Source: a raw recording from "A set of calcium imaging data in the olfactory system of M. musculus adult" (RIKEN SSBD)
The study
In vivo two-photon GCaMP imaging of sensory neuron cell bodies, their axon terminals in olfactory bulb glomeruli, and mitral/tufted cells, comparing activity during nasal airflow (natural breathing, artificial sniffing or continuous flow) and during odors at several dilutions.

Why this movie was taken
It is one trial of a series pairing one odor with periodic or continuous airflow; this one is labelled periodic, one artificial sniff per 0.6 s (inferred). The odor is 'Hex' (hexanoic acid or hexanal) 1:100, read from the file label. The target is mitral/tufted cells, probably their dendrites in glomeruli (inferred); the GCaMP variant is not recorded. Both panels show the same 509 x 24 µm strip (0.66 µm per pixel). Top: gray fluorescence, lightly smoothed. Bottom: dF/F against the mean of 47-52 s, 4 µm blur: black no change, red +30%, yellow +80%, white +150% or more, blue -25%, cyan -50%. There are 207 frames, 0.106 s apart, each the mean of 3 scans, covering 47.0-68.8 s of a 76 s recording. Stimulus and sniff times are not recorded; odor onset near 54 s is inferred from other sampled trials. Motion and bleaching are uncorrected, and detector offset is not subtracted. The trial was not chosen for its content and may be uneventful.

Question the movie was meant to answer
Does fluorescence along the strip change with the airflow or around the presumed odor period, and if so where, when and in which direction?

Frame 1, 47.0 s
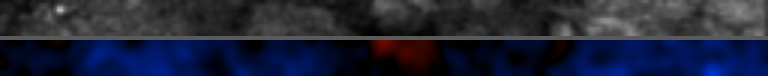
Mitral and tufted cells carry the olfactory bulb's output, and this strip probably crosses their dendritic tufts in several glomeruli. In each glomerulus, axons of sensory neurons sharing one odorant receptor release glutamate onto these tufts, while periglomerular and other interneurons shape the response by inhibition. GCaMP reports the resulting calcium, so it follows firing and synaptic drive with a lag. Earlier work shows that many sensory neurons also respond to the mechanical force of airflow, about half of those in the main epithelium [PMC4179545], so sniffing alone can make mitral/tufted cells oscillate; odor can then strengthen, suppress or shift that rhythm. This trial tests how hexanoic acid or hexanal alters activity during artificial sniffs, probably one every 0.6 s.

The network is now in its pre-odor state. Resting fluorescence outlines mottled neuropil patches, perhaps individual glomeruli, separated by dimmer gaps. Much of the neuropil sits modestly, about 10%, below its own 47-52 s mean, as expected if this moment falls in a low-calcium phase of the sniff cycle, though one frame cannot establish a rhythm. The only clear rise, about 10-14% in a rounded mid-strip patch beside a dim gap, could be local activity, but low baseline there makes dF/F sensitive to noise and tissue movement.

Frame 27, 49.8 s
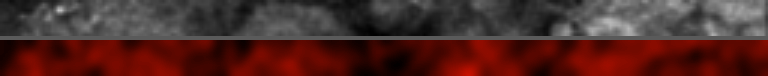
The mitral/tufted neuropil rises and falls as a group before the presumed odor, about once every 0.6 s, with no sustained change. In the brightest neuropil, calcium climbs to about 15-20% above its mean within 0.2-0.3 s and then declines to a similar level below it, with troughs near 47.1, 47.6, 48.3, 48.9 and 49.5 s. This fast rise and slower fall fit a burst of receptor input at each artificial sniff, followed by falling calcium as that input and mitral/tufted firing wane.

Companion trials with steady airflow lack this rhythm before odor, so pulsed airflow is its likely drive, rather than heartbeat or free breathing. In rats, too, the bulb's slow rhythm disappeared when nasal airflow was stopped or made continuous [PMC3027679]. The cycle reaches several patches together while bright landmarks stay in place, as a shared airflow input would predict. The rounded mid-strip patch follows only weakly, about 6% either side of its mean, and about 0.1 s late, so its higher calcium at 47.0 s may have been that delayed phase rather than noise.

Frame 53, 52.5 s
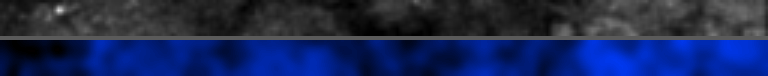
The mitral/tufted neuropil keeps its 0.6 s rhythm, without a lasting shift before the presumed odor. In the brightest neuropil, calcium drops from the high at 49.8 s to about 20% below its mean at 50.1 s, peaks near 50.3, 50.9, 51.6 and 52.1 s at about 15-20% above, and is again nearly 20% below now. The steady size of these cycles means that each artificial sniff delivers much the same drive and that the tufts neither adapt to it nor accumulate calcium.

The patches do not keep identical time. The brightest neuropil and the large patch toward the other end rise almost together, the dim patch just before the brightest neuropil follows about 0.06 s later, and the end beside the compact bright spot about 0.1 s later. The delays recur from cycle to cycle and in a companion trial with the same pulsed airflow. Later receptor input, inhibition or a different mitral/tufted mix could cause them. The compact bright spot barely dims as the neuropil falls, which argues against uniform dimming but does not exclude focus shifts.

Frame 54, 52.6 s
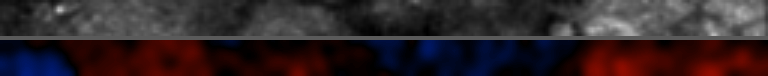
Most mitral/tufted neuropil is now on the fast upstroke of the cycle. Within one 0.1 s frame, the brightest neuropil swings from about 18% below its mean to 9% above, and the large patch near the other end from about 13% below to 7% above. Such a steep, shared rise fits a burst of receptor input at each sniff, and it still precedes the presumed odor.

The dim patch before the brightest neuropil recovers only slightly and stays below its mean, as it did at 50.2 s, at about the same point in the cycle. The end beside the compact bright spot has not turned upward yet, remaining about 5% below its mean and slightly lower in part of its tissue. It therefore trails further, perhaps through delayed input or inhibition. These staggered changes argue against uniform brightness flicker, though tissue tilting through focus could still produce them.

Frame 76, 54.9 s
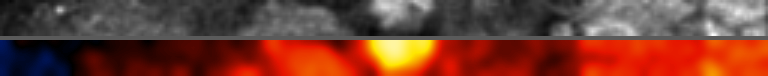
Mitral/tufted neuropil keeps its airflow rhythm through 54.5 s, then switches to a much stronger, selective excitation, probably the first odor-bearing sniff. Calcium is low at 53.0 and 54.2 s and high at 53.3 and 54.5 s, all within the earlier range. By 54.9 s, one rounded mid-strip patch, probably a glomerulus, is more than 100% above its mean, its neighbour about 50%, and the brightest neuropil about 35-50%. Folded onto 0.6 s, this moment should fall near a trough, so a sniff peak alone does not explain it.

The mid-strip patch had barely followed airflow, so its receptor input is probably weakly mechanosensitive but well driven by this odorant. The patch beyond it rises little, and the end near the compact bright spot stays slightly below its mean. This uneven pattern, with landmarks in place, fits receptor-specific input better than a focus shift. Whether the response persists or repeats with each sniff is still open.

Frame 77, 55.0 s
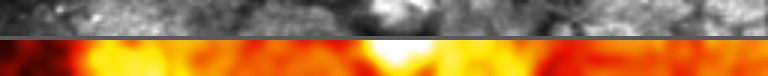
The odor response is now spreading to much more of the mitral/tufted neuropil. In about 0.1 s, the large patch near the compact bright spot leaps from under 10% to about 80% above its mean, and the dim patch before the brightest neuropil from about 20% to 80%. The mid-strip patch climbs past 150%, while its neighbour and the brightest neuropil gain less. The last note's selectivity was therefore partly a difference in latency.

Folded onto 0.6 s, this matches the upstroke at 52.6 s, so airflow drive may contribute, but these jumps are far larger. The dim patch lagged then and now rises sharply, so odor input may override or advance its usual phase. Glomeruli with more sensitive receptors probably fire first at this strong dose; differing inhibition or tufted and mitral timing could also stagger them. The far end reaches only about 10%, so recruitment remains uneven and uniform brightening or a focus shift is unlikely.

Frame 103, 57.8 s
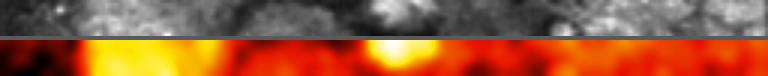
Mitral/tufted neuropil holds the odor response across several sniffs and keeps pulsing on the 0.6 s cycle. The brightest neuropil swings between about 25-40% and 70-75% above its mean, with peaks near 55.8, 56.3, 56.9 and 57.6 s. The mid-strip core reaches 150% or more at its peaks and empties only partly between them. The dim patch gives its largest burst on the first odor sniff, about 110%, then settles to peaks near 65%, probably through receptor adaptation or recruited inhibition. The end near the compact bright spot responds weakly, to about 28% at 55.3 s, before its pulses shrink. A small spot at the brightest neuropil's edge instead builds from about 45% to 90%, like the facilitating glutamate input reported on some mitral/tufted dendrites [PMC8059884].

The large patch changes its timing. Its peaks climb to about 125% by 55.7-56.2 s, then slip to about 115% or less, but they drift from nearly together with the brightest neuropil to about 0.2 s ahead by 57 s. It is then already losing calcium while the others are still rising. Its receptor input may arrive faster, or inhibition at each sniff may cut it short; the same drift in a companion pulsed-airflow trial makes chance unlikely.

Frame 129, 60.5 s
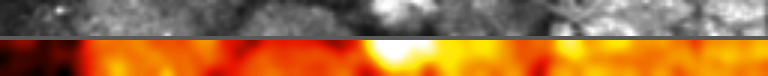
The odor response is now strongly sniff-patterned, with the large patch near the compact bright spot out of step with the rest. The brightest neuropil peaks near 58.2, 58.7, 59.4, 60.0 and 60.5 s at about 60-65% above its mean, falling to 20-30% in between, and the mid-strip patch, its neighbour and the dim patch keep time with it. This main group holds nearly its pre-odor place in the 0.6 s cycle, so odor has shifted the large patch rather than the others. The large patch peaks about 0.2 s before them and is down to roughly 40-65% around their peaks, an opposition a focus shift would hardly give.

Steady-airflow companion trials show the same offset while odor alone drives 0.6 s pulses, so odor input rather than mechanical force probably sets it. Faster receptor input could explain it, or each odor pulse could recruit inhibition that cuts into a sustained excitation. The large patch's peaks sink from about 100% to 85%, while the dim and mid-strip patches hold theirs, so local adaptation or inhibition is likelier than odor loss. The small spot still builds, to about 100%, while the far end pulses only weakly above baseline.

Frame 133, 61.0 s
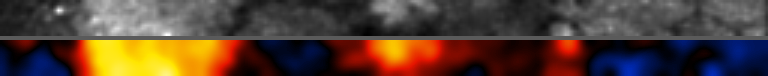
The odor drive now appears to end for most mitral/tufted neuropil. After the last shared peak, the brightest neuropil loses calcium from about 60% above its mean to 5% below in 0.4 s, falling straight through the time of the next expected upstroke, and the mid-strip patch's neighbour and the dim patch also empty to near baseline. Companion trials with either kind of airflow lose their response at almost the same time, so a common odor offset, about 6 s after onset, is more likely than a local event. The mid-strip core still holds about 70% as its calcium clears.

The large patch near the compact bright spot instead climbs from about 40% to 75% between 60.6 and 61.0 s, although no new odor burst appears elsewhere. Steady-airflow trials show the same extra rise after their last odor pulse. This resembles release from pulse-locked inhibition of a patch whose excitation outlasts the odor, perhaps through slow receptor shut-off, and weakens the idea that each burst is simply an early response to a sniff. The other patches start falling before it rises, so inhibition set off by this burst cannot start their decline.

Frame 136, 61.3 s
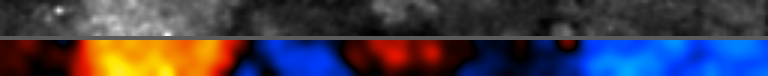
Mitral/tufted neuropil outside the large patch keeps losing calcium through a predicted airflow peak. The brightest neuropil slides frame by frame from about 5% to 30% below its mean, deeper than its pre-odor troughs near 20%, and the mid-strip patch's neighbour falls to about 20% below. The end beside the compact bright spot still makes a small peak of about 5% on time, so a sniff probably did arrive; the other patches failed to show a response to it.

Steady-airflow companion trials sink below baseline at the same time, so this undershoot follows odor withdrawal and does not need a missed sniff. Adapted receptor neurons may be releasing less glutamate than before odor, or interneurons recruited by odor may still be inhibiting the tufts. In other work, suppressed mitral/tufted calcium was nearly always matched by reduced glutamate input, with little evidence for lateral inhibition [PMC8059884], but neither is measured here.

The large patch eases only to about 60-65%, while the mid-strip core falls from about 70% to 25%. Landmarks hold, which argues against a whole-strip focus shift.

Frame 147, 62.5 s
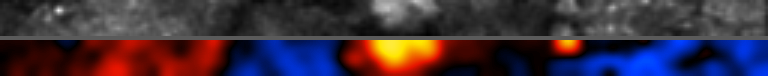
Airflow regains its grip on most mitral/tufted neuropil, now from a calcium level below the pre-odor mean. The brightest neuropil bottoms near 38% below at 61.5 s, then pulses weakly up to about 18% and 10% below at 61.8 and 62.3 s. This renewed rhythm makes a missed sniff a poor explanation for the undershoot.

The mid-strip core falls to about 5% at 61.5 s, rebounds to about 95% at 61.8 s, drops to 30% and returns to about 90% now. It barely followed airflow before odor, and in steady-airflow trials it stays below baseline after odor without such bursts. Sniffs therefore now drive it strongly, probably by lifting residual odor from the nose or because odor left its receptor neurons more sensitive to airflow. The small spot also empties almost completely, then pulses with it to about 60%; it may be a separately driven dendrite or tufted cell.

The large patch peaks near 80% at 61.5 s and 55% at 62.1 s, when the others are lowest, and dips as they rise. Its excitation is fading but is still interrupted at each sniff, perhaps by airflow-recruited inhibition, since steady-airflow trials show a smooth decay instead.

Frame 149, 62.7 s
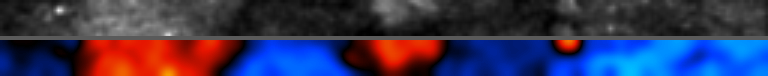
Mitral/tufted neuropil swings again between its two phase groups within about 0.2 s. The mid-strip core loses more than half its response, from about 90% to 40% above its mean, and the small spot fades more gently, while the large patch near the compact bright spot recovers from about 17% to 30%. Its lingering excitation has therefore weakened but not ended, and the low at 62.5 s was partly a trough.

The brightest neuropil sinks from about 15% to 33% below its mean, and the mid-strip patch's neighbour to about 28% below. Losing calcium below the pre-odor level implies less ongoing firing or airflow-driven input, through adapted receptor neurons or persisting inhibition. These drops are already under way while the large patch has barely risen, so its new burst may prolong the suppression but probably does not start it. Neighbouring patches moving oppositely argue against a focus shift.

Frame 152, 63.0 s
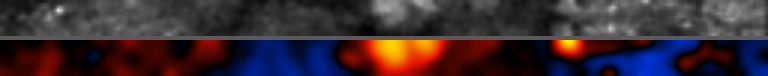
Mitral/tufted neuropil enters its next sniff upstroke, and the suppressed population climbs back toward its pre-odor level. The mid-strip core bottoms near 22% above its mean at 62.8 s, then jumps to about 70% by 63.0 s, and the small spot rises with it to nearly 75%. Over the same two frames, the brightest neuropil goes from about 34% below its mean to 5% below, and the mid-strip patch's neighbour recovers to about 10% below.

The large patch holds near 30% through 62.8 s, then falls to about 5% as the others rise, so the opposition between phase groups persists. Its fading could suggest that it drives the others' suppression, but in steady-airflow trials the brightest neuropil stays near 40% below its mean while the large patch is already below baseline. It is therefore probably not the main source. Continued strong mid-strip pulses suggest that each sniff still carries some odor or meets sensitized receptor neurons there.

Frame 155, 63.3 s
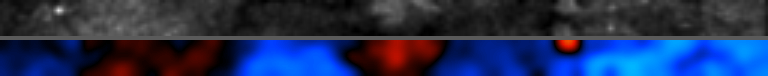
Most mitral/tufted neuropil empties of calcium again as the sniff's excitation wanes, and suppression returns at nearly full depth. The mid-strip core falls from about 70% to 20% above its mean, similar to its last trough, while the small spot declines more slowly. The brightest neuropil, barely back at baseline, sinks frame by frame to about 33% below its mean, and the mid-strip patch's neighbour to about 30% below.

The large patch drops to baseline by 63.1-63.2 s, then regains only about 5%, against about 30% one cycle earlier. Suppression just as deep beside such weak activity is further evidence that this patch is not its main source. Glomeruli outside the strip, lingering interneuron activity or depressed receptor input are likelier. Its small rise while others fall preserves the opposed timing and makes uniform dimming unlikely.

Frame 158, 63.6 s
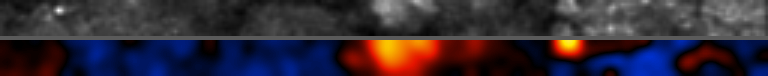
Mitral/tufted neuropil enters another sniff upstroke, one cycle after the peak at 63.0 s. Most patches stay low at 63.4 s, then rise together within about 0.1 s, as a burst of receptor input would produce. The mid-strip core climbs from about 10% to 65% above its mean. The small spot, which kept about 35-40% at its trough, reaches about 85%, more than on the previous sniff, so its calcium may be summing across sniffs.

The brightest neuropil returns from about 32% below its mean to 4% below, and the mid-strip patch's neighbour to about 8% below. This swing nearly matches the pre-odor one but is shifted downward, so sniff drive probably still arrives on top of inhibition or reduced ongoing firing; bleaching could add to the shift.

The large patch instead slips from about 5% above to 8% below its mean. Its odor excitation is nearly spent, yet its opposed timing persists, so the circuit has not returned to its pre-odor state.

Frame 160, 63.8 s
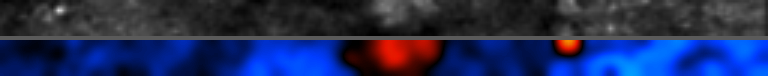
Mitral/tufted calcium falls across nearly the whole strip as this sniff's excitation ends, but the patches clear at different speeds. The brightest neuropil drops first and fast, from near baseline to about 16% below its mean by 63.7 s and 26% below now. The mid-strip core barely eases at first, then falls from about 60% to 30% above its mean, so its receptor input or firing probably lasts longer. The small spot falls from about 85% to 50%, and the mid-strip patch's neighbour to about 25% below its mean.

The large patch slips slightly, to about 10% below its mean, rather than clearly rising as the others fall. One cycle earlier it was also in its trough and regained a little only at 63.3 s, so lost opposition is not established, but this trough is deeper, consistent with its odor drive being spent. The end near the compact bright spot also loses its small rise. A shared focus change could add to this common dimming, but would not readily explain the staggered decline.

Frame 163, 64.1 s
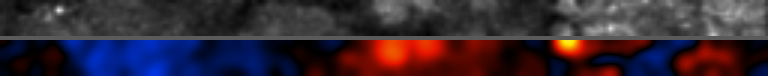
Most mitral/tufted neuropil enters the next sniff upstroke, about 0.5-0.6 s after the last, and the suppressed population recovers further than in recent cycles. The brightest neuropil goes from about 32% below its mean at 63.9 s to around baseline, with parts about 15% above. The mid-strip patch's neighbour climbs from about 28% below to its mean. Bleaching therefore cannot explain much of the downward shift seen at 63.6 s. Suppression is probably easing at the peak of each sniff, although the preceding trough was still deep.

The dim patch before the brightest neuropil is already above its mean at 64.0 s, while the brightest neuropil is still about 15% below. The dim patch lagged before odor and now leads slightly, so its timing has not returned to the pre-odor order. The mid-strip core rebounds from about 10% to 40%, and the small spot to just over 80%.

The large patch stays about 10-15% below its mean through both the others' trough and their rise. Its opposed pulse has therefore nearly vanished, probably because its odor drive is spent, yet it has not clearly rejoined the airflow rhythm.

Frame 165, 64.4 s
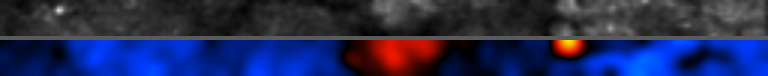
Most mitral/tufted neuropil is losing calcium again as this sniff's excitation wanes, in the staggered order of the previous cycle. The brightest neuropil is already slipping at 64.2 s, while the mid-strip core slightly gains. By 64.4 s the former lies about 20% below its mean, with parts near 30% below, and the latter has eased to about 28% above. The dim patch declines only gently, to about 5% below its mean. The fuller recovery at 64.1 s was therefore confined to the sniff peak, and suppression still returns between sniffs.

The large patch sinks from about 13% to 19% below its mean, falling with the others instead of rising against them. This supports loss of its opposed odor pulse, and perhaps a weak return to shared airflow timing, though slow suppression or bleaching could also explain the decline. The small spot remains near 70%, against about 55% at the matched time a cycle earlier, probably through stronger drive or calcium carried over between sniffs.

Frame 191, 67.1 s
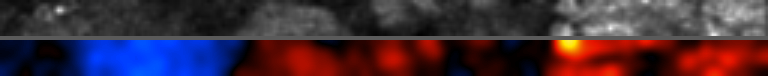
Most mitral/tufted neuropil is returning to airflow-driven activity, while the large patch near the compact bright spot stays suppressed. On a steady 0.6 s rhythm, the brightest neuropil's peaks climb from about 6% above its mean at 64.8 s to 16% now, with troughs still near 21-27% below. The mid-strip patch's neighbour recovers alongside it, to about 15% above. Whatever withheld activity after odor is lifting gradually, and the recovered peaks leave little room for bleaching.

The mid-strip patch still pulses, about 0.08 s behind the brightest neuropil, but its peaks dwindle from about 30% to 15-20% and its troughs reach or pass baseline, so its odor drive is mostly gone. The small spot stays high and pulses strongly, between about 50% and 90%; in steady-airflow trials it is silent by now, so sniffs are probably driving it.

The large patch lies about 20-28% below its mean, yet its small pulses are again in step with the others, a weak return to airflow timing. It is also depressed in steady-airflow trials, so it has lost ongoing drive as well as sniff responses. Adapted receptor neurons could explain both, since mechanosensitivity needs the same CNGA2 channel as odor responses [PMC4179545]; local inhibition is an alternative.

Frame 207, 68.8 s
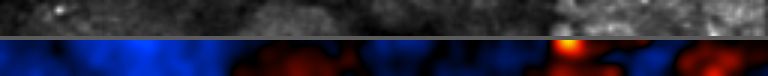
Mitral/tufted neuropil is now mostly back on the airflow rhythm, with traces of the odor response left behind. The brightest neuropil is about 18% below its mean at 67.4 s, 19% above at 67.7 s, 21% below at 68.0 s and 17% above at 68.3 s, close to its pre-odor range. The mid-strip patch's neighbour follows it. Suppression there has largely lifted, whether it came from inhibition or from adapted receptor input.

The large patch still swings only between about 18% and 29% below its mean, in step with its neighbours and slightly more strongly than at 65-67 s. Airflow drive is therefore returning to it against lasting adaptation or inhibition.

The mid-strip patch peaks near 20%, about 0.1 s after the brightest neuropil, then drops to about 8% below its mean. Its pre-odor delay is back, but its pulses are still larger than before odor. The small spot keeps pulsing between roughly 55% and 90% with each sniff. The same happens in a companion pulsed-airflow trial but not under steady airflow, so renewed sniff-driven activity is likelier than stagnant calcium or a tissue shift.

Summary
Mitral/tufted dendrites probably pool receptor-neuron input within glomeruli, while local interneurons restrain their output. From 47.0 to 54.8 s, calcium in most neuropil rose and fell up to about 20% around its mean every 0.6 s, one cycle per artificial sniff. At 54.9 s the mid-strip core passed 100%; by 55.0 s most patches had joined, the large patch near the compact bright spot reaching about 75%, while the adjacent end responded weakly, to 28% at most.

The response lasted about 6 s and pulsed with every sniff. The large patch drifted to about 0.2 s ahead of the others by 57 s. After the last shared peak at 60.5 s most patches emptied together, probably at odor offset, and the brightest neuropil sank to about 38% below its mean while the large patch rose once more. Afterwards the mid-strip patch and a small spot burst with each sniff, the large patch faded below its mean from about 63.6 s, and most neuropil regained nearly its pre-odor rhythm by 67-68.8 s. The large patch remained 20-30% low.

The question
Largely answered. Fluorescence follows airflow: a 0.6 s rhythm is present before odor here and in the other pulsed-airflow trial, but absent before odor in two steady-airflow trials. A strong increase starts at 54.9 s, is widespread at 55.0 s, is largest mid-strip and ends near 60.9 s, at nearly the same time in all four trials. Decreases follow, in the brightest neuropil from 61.0 s, recovering by about 67 s, and in the large patch from about 63.6 s to the end. Opposite changes in neighbouring patches and stable landmarks argue against a whole-strip focus shift. Stimulus times are not recorded and there is no odor-free trial, so odor causation and exact onset and offset remain inferred.

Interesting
1. The large patch rose with the brightest neuropil before odor but was out of step with it from about 57 to 63.5 s. It made one more rise after the last odor pulse, in steady-airflow trials too, as if its sustained excitation were cut at each pulse and then released. The opposition is clear; pulse-locked inhibition is a guess, with faster receptor input an alternative. Receptor-terminal imaging and GABA-receptor block would separate them.

2. The mid-strip patch barely followed airflow before odor, yet burst to about 95% on sniffs after it. A small spot did the same, building during odor, emptying at 61.5 s, then pulsing between 55% and 90% to the end. Both occur in the two pulsed-airflow trials and neither under steady airflow. I am fairly confident that sniffs drive them; whether they carry residual odor or meet sensitized receptor neurons is unknown. Clean-air flushing, or switching airflow off after odor, would tell.

3. The large patch went from strong excitation to lasting suppression while its neighbours regained their rhythm, and only a weak in-step pulse returned. The same fall under steady airflow points to lost ongoing drive, not just lost sniff responses. Adapted receptor neurons or local inhibition could do this. A longer recovery period and glutamate imaging on the tufts would separate them.

